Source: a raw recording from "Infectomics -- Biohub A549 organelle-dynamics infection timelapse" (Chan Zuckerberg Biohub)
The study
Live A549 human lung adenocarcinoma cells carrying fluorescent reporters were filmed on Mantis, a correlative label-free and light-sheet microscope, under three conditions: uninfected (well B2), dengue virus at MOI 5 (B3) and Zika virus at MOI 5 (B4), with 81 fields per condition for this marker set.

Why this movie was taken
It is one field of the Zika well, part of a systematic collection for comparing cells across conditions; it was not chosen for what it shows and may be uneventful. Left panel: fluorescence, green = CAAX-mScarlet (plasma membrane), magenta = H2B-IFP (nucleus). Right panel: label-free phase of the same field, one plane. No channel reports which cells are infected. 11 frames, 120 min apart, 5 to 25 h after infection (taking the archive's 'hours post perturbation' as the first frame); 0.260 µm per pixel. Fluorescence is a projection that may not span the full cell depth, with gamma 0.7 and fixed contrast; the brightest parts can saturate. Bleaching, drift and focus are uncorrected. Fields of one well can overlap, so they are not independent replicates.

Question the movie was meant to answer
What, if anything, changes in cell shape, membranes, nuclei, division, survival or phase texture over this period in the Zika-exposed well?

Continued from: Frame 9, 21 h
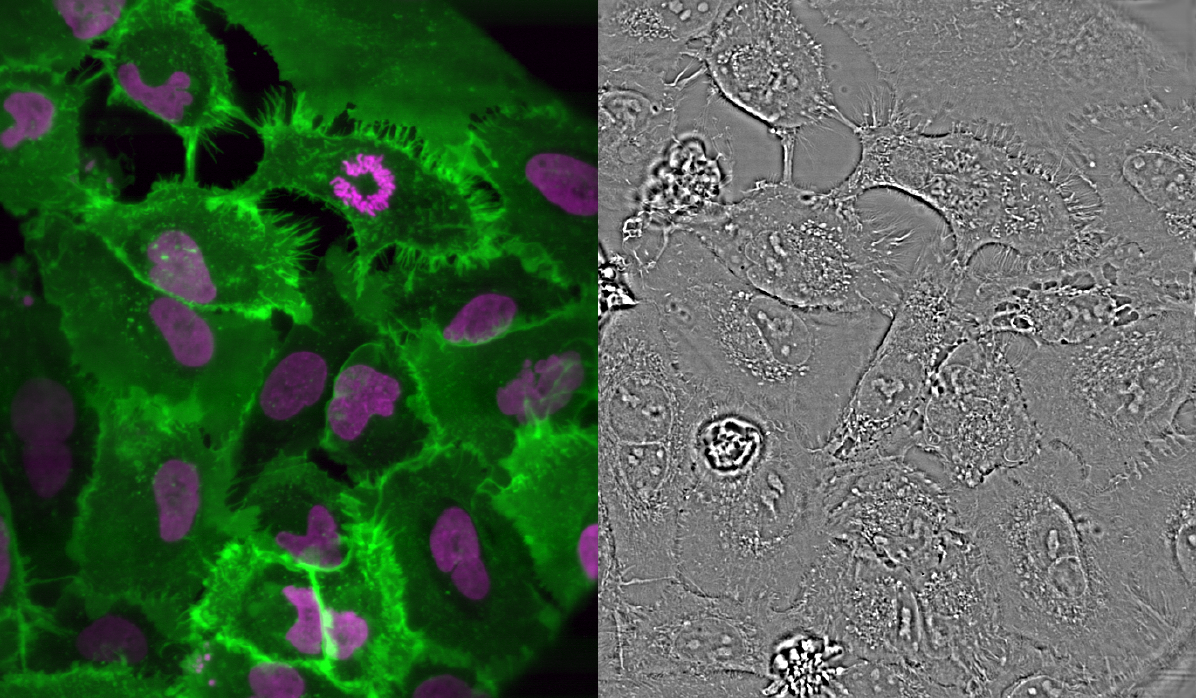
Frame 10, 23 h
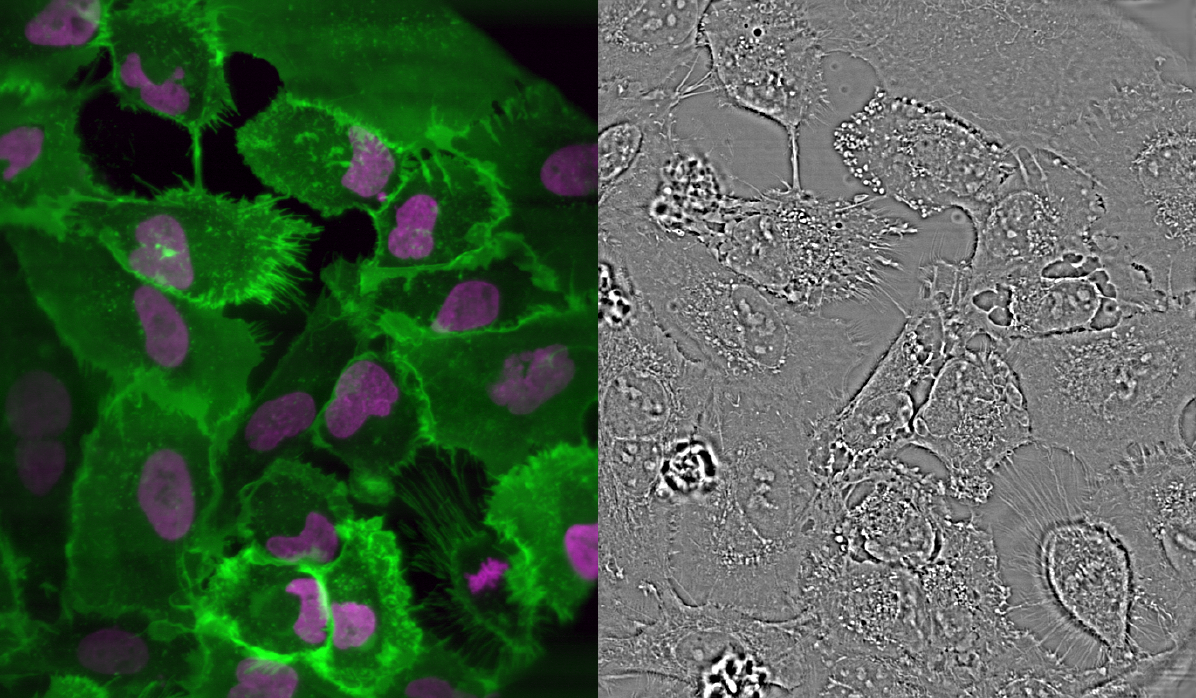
The upper-right cell has completed mitosis: its prometaphase ring is replaced by two respreading daughters, each with a decondensed nucleus. The left daughter still has a beaded phase margin, as expected while it reattaches. A small H2B-positive dot beside its nucleus could be a micronucleus from missegregated chromatin, though one frame cannot establish that.

A second cell, at lower right, has entered mitosis. Its constricted nucleus has become a compact, ragged chromosome mass, probably near metaphase, and its body has rounded into a teardrop, leaving an array of retraction fibres on the substrate it vacated. Exposure to virus has therefore not stopped division here.

The vacuole-like compartments in the right-hand cell have enlarged and partly merged, the biggest now about 60 µm², and they ring its nucleus and granular cytoplasm while its CAAX borders stay continuous. This growth over 2 h favours swelling of an internal compartment over a fold. Between the lower-central cells, by contrast, dark spindle-shaped spaces lack CAAX signal, so there the cells are pulling apart. The right-hand lobed nucleus is more compact, so its earlier broken look was not progressive fragmentation. The central cell pulls back, trailing long fibres on its right, and its tether persists. I see no new death. The vacuoles fit a known Zika effect but remain unassigned.

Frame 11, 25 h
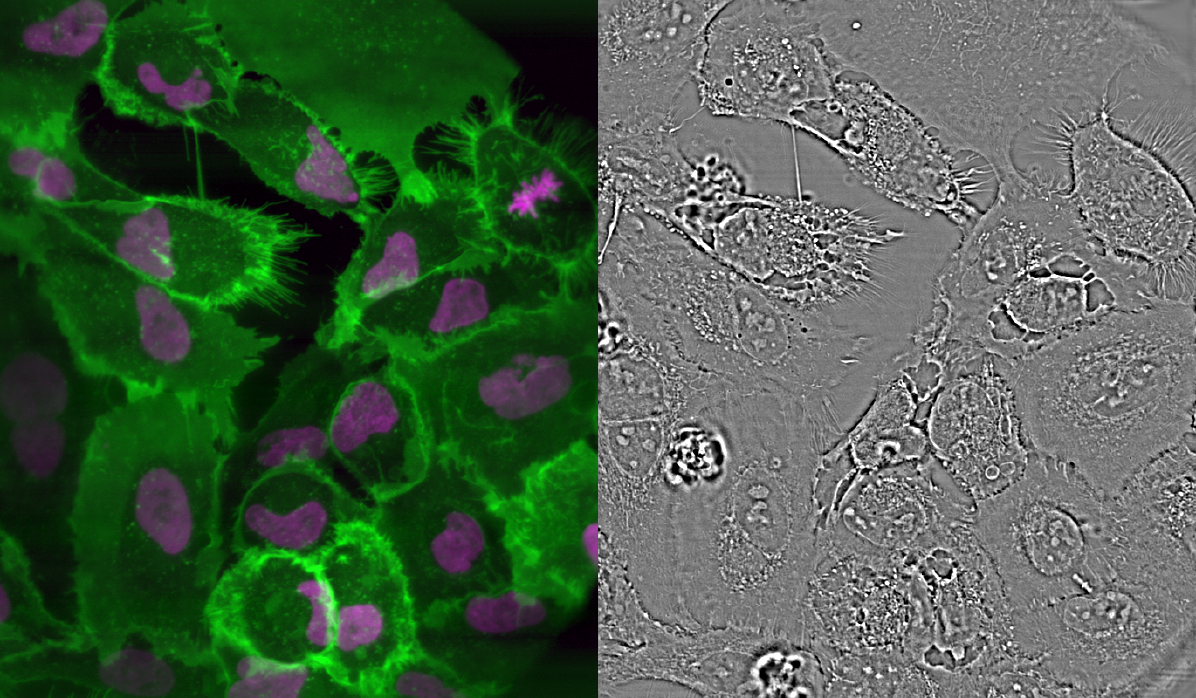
The lower-right cell has completed mitosis: its compact chromosome mass is replaced by two decondensed nuclei in flattened daughters, which now cover the fibre-lined bare substrate. A short, bright phase bar between them is probably the midbody.

A third cell, at the upper right, has gone from a smooth interphase nucleus to a plate of condensed chromosomes with protruding arms, so it is near metaphase. Its withdrawing margin leaves dense retraction fibres and opens small gaps beside it.

The earlier left daughter has elongated against the top cell, and its H2B-positive dot persists at the nuclear tip. That makes a micronucleus or bleb more likely than loose debris. The tether to the central cell is thinner, and one nucleus in the lower-central pair narrows further into a crescent.

Vacuole-like compartments still ring the right-hand cell's nucleus, and similar dark-centred outlines now appear in the central cell and one of the lower-central pair, so the change may be spreading through the field. Another Zika-well field develops the same honeycomb around nuclei by 19-25 h, while three uninfected fields do not. That favours a Zika effect, though no channel confirms infection.

I see no new death. Division continues to 25 h despite four earlier probable deaths.

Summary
This A549 sheet remodels through adhesion, migration, division and death. From 5 to 11 h, well-spread cells extend lamellae over free substrate and one another; the left gap shrinks from about 2,460 to 810 µm² and is sealed by 21 h, while the upper gap narrows, splits or reopens. CAAX-rich fibres mark where margins withdraw while staying attached. H2B-labelled nuclei bend, lobe and sometimes smooth again as cells move.

Two small, dim-H2B cells at 13 h that flatten by 15-17 h are probably daughters of an unseen division. By 19 h two cells become bubbly remnants with chromatin fragments, probably by apoptosis, and two more remnants, one at the field edge, follow by 21 h. The upper death widens the gap, and the central cell contracts while tethered to a neighbour; neighbours seal the lower site.

Mitosis is then caught directly: one cell in prometaphase at 21 h has divided by 23 h, another condensed at 23 h has divided by 25 h, and a third is near metaphase at 25 h. Vacuole-like compartments appear around one nucleus at 21 h, enlarge by 23 h, and similar ones are seen in more cells by 25 h.

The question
The movie answers partly. Shape and membrane contacts change throughout, with marked retraction around the upper gap at 19-25 h. Nuclear lobing is present at 5 h, and one knobbed nucleus carries its lobe from the first frame, so lobing is not a clear progressive effect. Four probable deaths appear at 19-21 h, while mitoses at 21, 23 and 25 h show that division continues. Most cells survive.

Compared with three uninfected fields (two overlapping), division and nuclear lobing are not distinctive, since both occur there. Fresh bubbly remnants with fragmented chromatin and phase-dark perinuclear vacuoles do differ: I found neither in the uninfected fields through 25 h, while another Zika-well field shows both. These are the best candidates for virus effects, and their timing fits other work, where infected A549 cells begin to round at around 24 h [PMC9431523]. With no infection marker and one well per condition, they remain associations.

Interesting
First, phase-dark compartments ring the right-hand cell's nucleus at 21-25 h, with CAAX signal continuing across them, so they are probably vacuoles; spaces between lower-central cells are true gaps. In other work Zika causes ER-derived vacuoles and paraptosis-like death [PMC6971992]. Confidence is high that the texture changed, moderate for vacuoles, low for ER origin. Staining for ER and viral antigen, with fluid-phase dextran and z-stacks, would discriminate.

Second, the left daughter at 23 h has an H2B-positive dot that persists at its nuclear tip at 25 h. It could be a micronucleus from missegregation, or a nuclear bleb; confidence is moderate to low. An uninfected cell carries a similar dot for hours, so it is not specific to Zika. Faster three-dimensional imaging of anaphase, with lamin and centromere staining, would test its origin.

Third, the apoptotic-looking remains persist after death, the lower-left one through 25 h, even though neighbours close the sheet around it. This could mean extrusion without engulfment; confidence is moderate for persistence, low for mechanism. Caspase and annexin V reporters plus z-stacks would test it.

